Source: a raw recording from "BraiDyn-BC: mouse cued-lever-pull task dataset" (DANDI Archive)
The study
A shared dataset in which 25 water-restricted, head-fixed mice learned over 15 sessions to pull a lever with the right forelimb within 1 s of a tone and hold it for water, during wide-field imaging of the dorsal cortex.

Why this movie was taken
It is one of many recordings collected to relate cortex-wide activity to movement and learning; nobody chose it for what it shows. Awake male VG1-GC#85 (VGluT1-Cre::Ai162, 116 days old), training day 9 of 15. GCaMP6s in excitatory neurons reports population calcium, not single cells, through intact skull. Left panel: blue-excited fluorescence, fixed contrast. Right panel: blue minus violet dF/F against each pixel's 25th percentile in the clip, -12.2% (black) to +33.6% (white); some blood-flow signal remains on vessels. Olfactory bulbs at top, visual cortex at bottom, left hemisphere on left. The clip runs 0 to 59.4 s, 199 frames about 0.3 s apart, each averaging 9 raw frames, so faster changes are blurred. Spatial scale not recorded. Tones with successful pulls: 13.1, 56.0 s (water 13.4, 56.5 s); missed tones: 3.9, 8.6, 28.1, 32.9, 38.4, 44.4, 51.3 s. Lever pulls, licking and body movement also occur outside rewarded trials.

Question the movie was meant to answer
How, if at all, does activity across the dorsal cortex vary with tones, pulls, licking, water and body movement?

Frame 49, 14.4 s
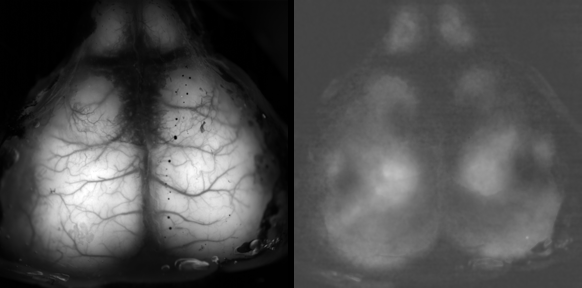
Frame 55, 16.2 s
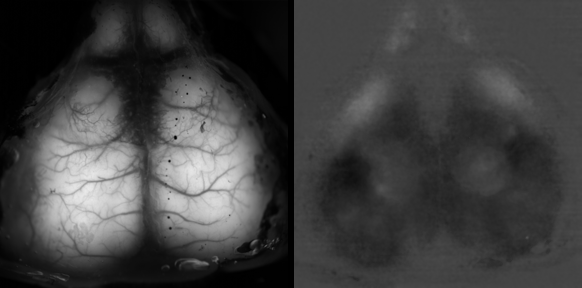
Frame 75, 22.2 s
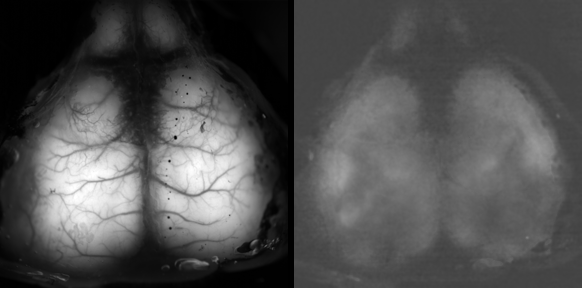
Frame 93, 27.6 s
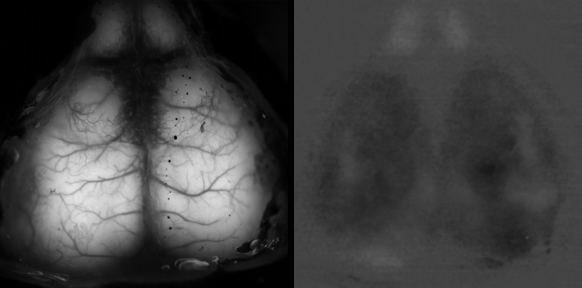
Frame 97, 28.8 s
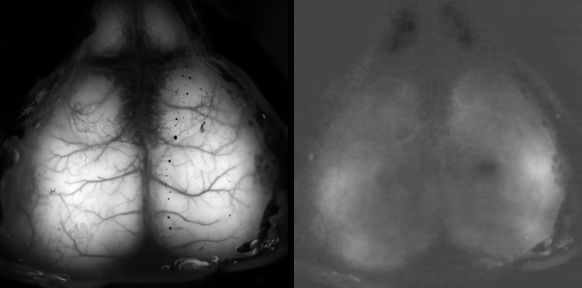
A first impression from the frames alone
Barrel cortex goes low, with active tissue around it, while limb/trunk areas are driven by pulling. Seen: a discrete low zone in barrel territory lies beside active limb/trunk cortex at 0.0, 14.4-15.0, 23.7-25.2, 40.5 and 57.6 s. At 23.7 s active tissue lies in front of, behind and lateral to it, so it is a hole rather than just the edge of the focus. At 13.2 s the same region was among the most active. Inference: whisking may stop during holding, or limb drive may recruit lateral inhibition of the neighbouring whisker map. Known: cross-area inhibition exists in somatosensory cortex, but its action here was not tested.

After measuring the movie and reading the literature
Whisker cortex patch stays dim during some pulls
In one mouse, a patch of whisker-responsive cortex stayed dim next to bright limb cortex during 6 of 9 lever pulls on the left side and 3 of 9 on the right, and whether it was switched off or just not driven could not be tested.

The tests that would decide the cause, whisker motion and silencing of interneurons, could not be run. What follows is about the pattern in one mouse.

During lever pulls, limb/trunk cortex lit up on both sides while a lateral patch stayed dim. The patch was enclosed by brighter tissue on all four sides in 6 of 9 pulls on the left and 3 of 9 on the right, and never in 141 frames away from pulls. Three brief pulls gave no hole on either side. Against the limb focus, the patch went from about +2 to -12%.

Aligned whisker-pad stimulation in the same animal puts the patch just in front of the earliest response, and largely within the late response to one of two stimuli. A posterior whisker-responsive strip stayed active at 14-15 s. "Anterior whisker-responsive cortex" fits better than the whole barrel field.

The patch was not clearly driven down. Its own level during pulls was not significantly lower (p=0.16 and 0.09). From before to during the hold it fell in 4 of 8 pulls on the left and 6 of 8 on the right, and rose in the others. The large fall after the 13 s burst was no faster than falls without pulls. Licking alone did not give it.

Simple suppression by limb cortex is weakened because both areas were bright together at 0.6-1.2, 13.5, 25.8 and 41.7 s. Suppression tied to the hold remains possible: with global activity, licking and load in the model, pulling still predicts -5 to -7%.

Could processing make it? Violet subtraction enlarges it, but it remains in blue alone (6 of 9 pulls each side) and after violet regression (4 and 5 of 9). The left hole survives other baselines; the right one nearly vanishes with a 10th-percentile baseline. Nine-frame averaging blurs onset order but cannot make a seconds-long hole. The one-minute excerpt was not chosen for this, but six to nine pulls are few, and the region was picked from the same frames.

Day 15 of the same mouse repeats it on the left in 5 of 11 pulls and on the right in none. Three other mice show limb-weighted activity without a clear hole, though their whisker area was not located.

The source plots pull-aligned maps for one session and does not mention a whisker dip in the text read. The nearest opened paper, PMC8285666, shows orofacial suppression after whisker input. My view, about 60%: an undriven patch beside driven cortex.

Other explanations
1. Active inhibition by limb cortex or by the hold state (about 20%). For: bilateral, adjacent, negative pull term in the model, falls from pre-pull level in most right-side pulls. Against: limb and whisker signals are high together at 13.5 s (L 24/24), 25.8 s (L 17/16, R 16/24), 41.7 s (R 14/20) and 0.6-1.2 s, no drop below baseline, no clear hole in 3 other mice. Hold-specific inhibition is not excluded; excitatory-cell calcium cannot show it.
2. Whisking falls during holds (not separable from the best account; untested). For: high whisker-cortex signal just before the 13 s pull and rebound after the 23 s pull. No whisker measure available.
3. Blood-flow residue or violet over-subtraction as main cause (about 10%). For: rebuilt violet differs about 3% between hole and limb in pulls and enlarges the contrast. Against: hole present in blue alone and after violet regression. Blue also carries blood absorption, and violet was rebuilt from an 8-bit panel, so this is not settled.
4. Baseline choice or display (about 10% for the enclosed shape, not for the limb contrast). Left: 5-6 of 9 pulls with median, mean or 10th-percentile baseline. Right depends on it: 3-4 of 9 with median or mean, only 1 of 9 with the 10th percentile.

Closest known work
Nearest: PMC8285666 (opened, passages). Wide-field and spiking data show orofacial cortex transiently suppressed after a whisker stimulus in trained mice. Same: one somatosensory area up, a neighbour down, in a task. Differs: other direction, stimulus not pull, and it has spike and causal evidence. Left as new: only a description of a dim whisker patch in one mouse during forelimb pulling.
PMC12307678 (opened, source): same data; no such dip in text read.
PMC9671502 (opened, passages): self-initiated lever pulls, limb cortex most informative, negative phase before pulls; no local hold-period low in passages read.
PMC10097678 (opened, passages): handle holding with passive limb movement activates forelimb S1 and M1; no whisker-area decrease in passages read.
PMC3400596 (opened, passages): paw responses in anaesthetised rats; no whisker inhibition found in passages read.
PMC10860602, PMC7142160 (abstract only): whisking inputs to barrel cortex; early suppression in association areas.

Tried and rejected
- Every pull makes a hole: rejected, 6 of 9 L, 3 of 9 R.
- True fall below baseline: not found.
- Unusually fast decline at pull: not found.
- Lick explanation: lick-only frames lack the low.
- High limb signal always means low whisker signal: rejected.
- Hole over the earliest whisker focus: rejected, in front with partial overlap.
- General across mice: not supported.
- First whisker stimulus as early localiser: unusable, it fell in a spontaneous wave; its late 80% region misses the hole.
- Baseline dependence: right-side hole nearly lost with a 10th-percentile baseline (1 of 9).

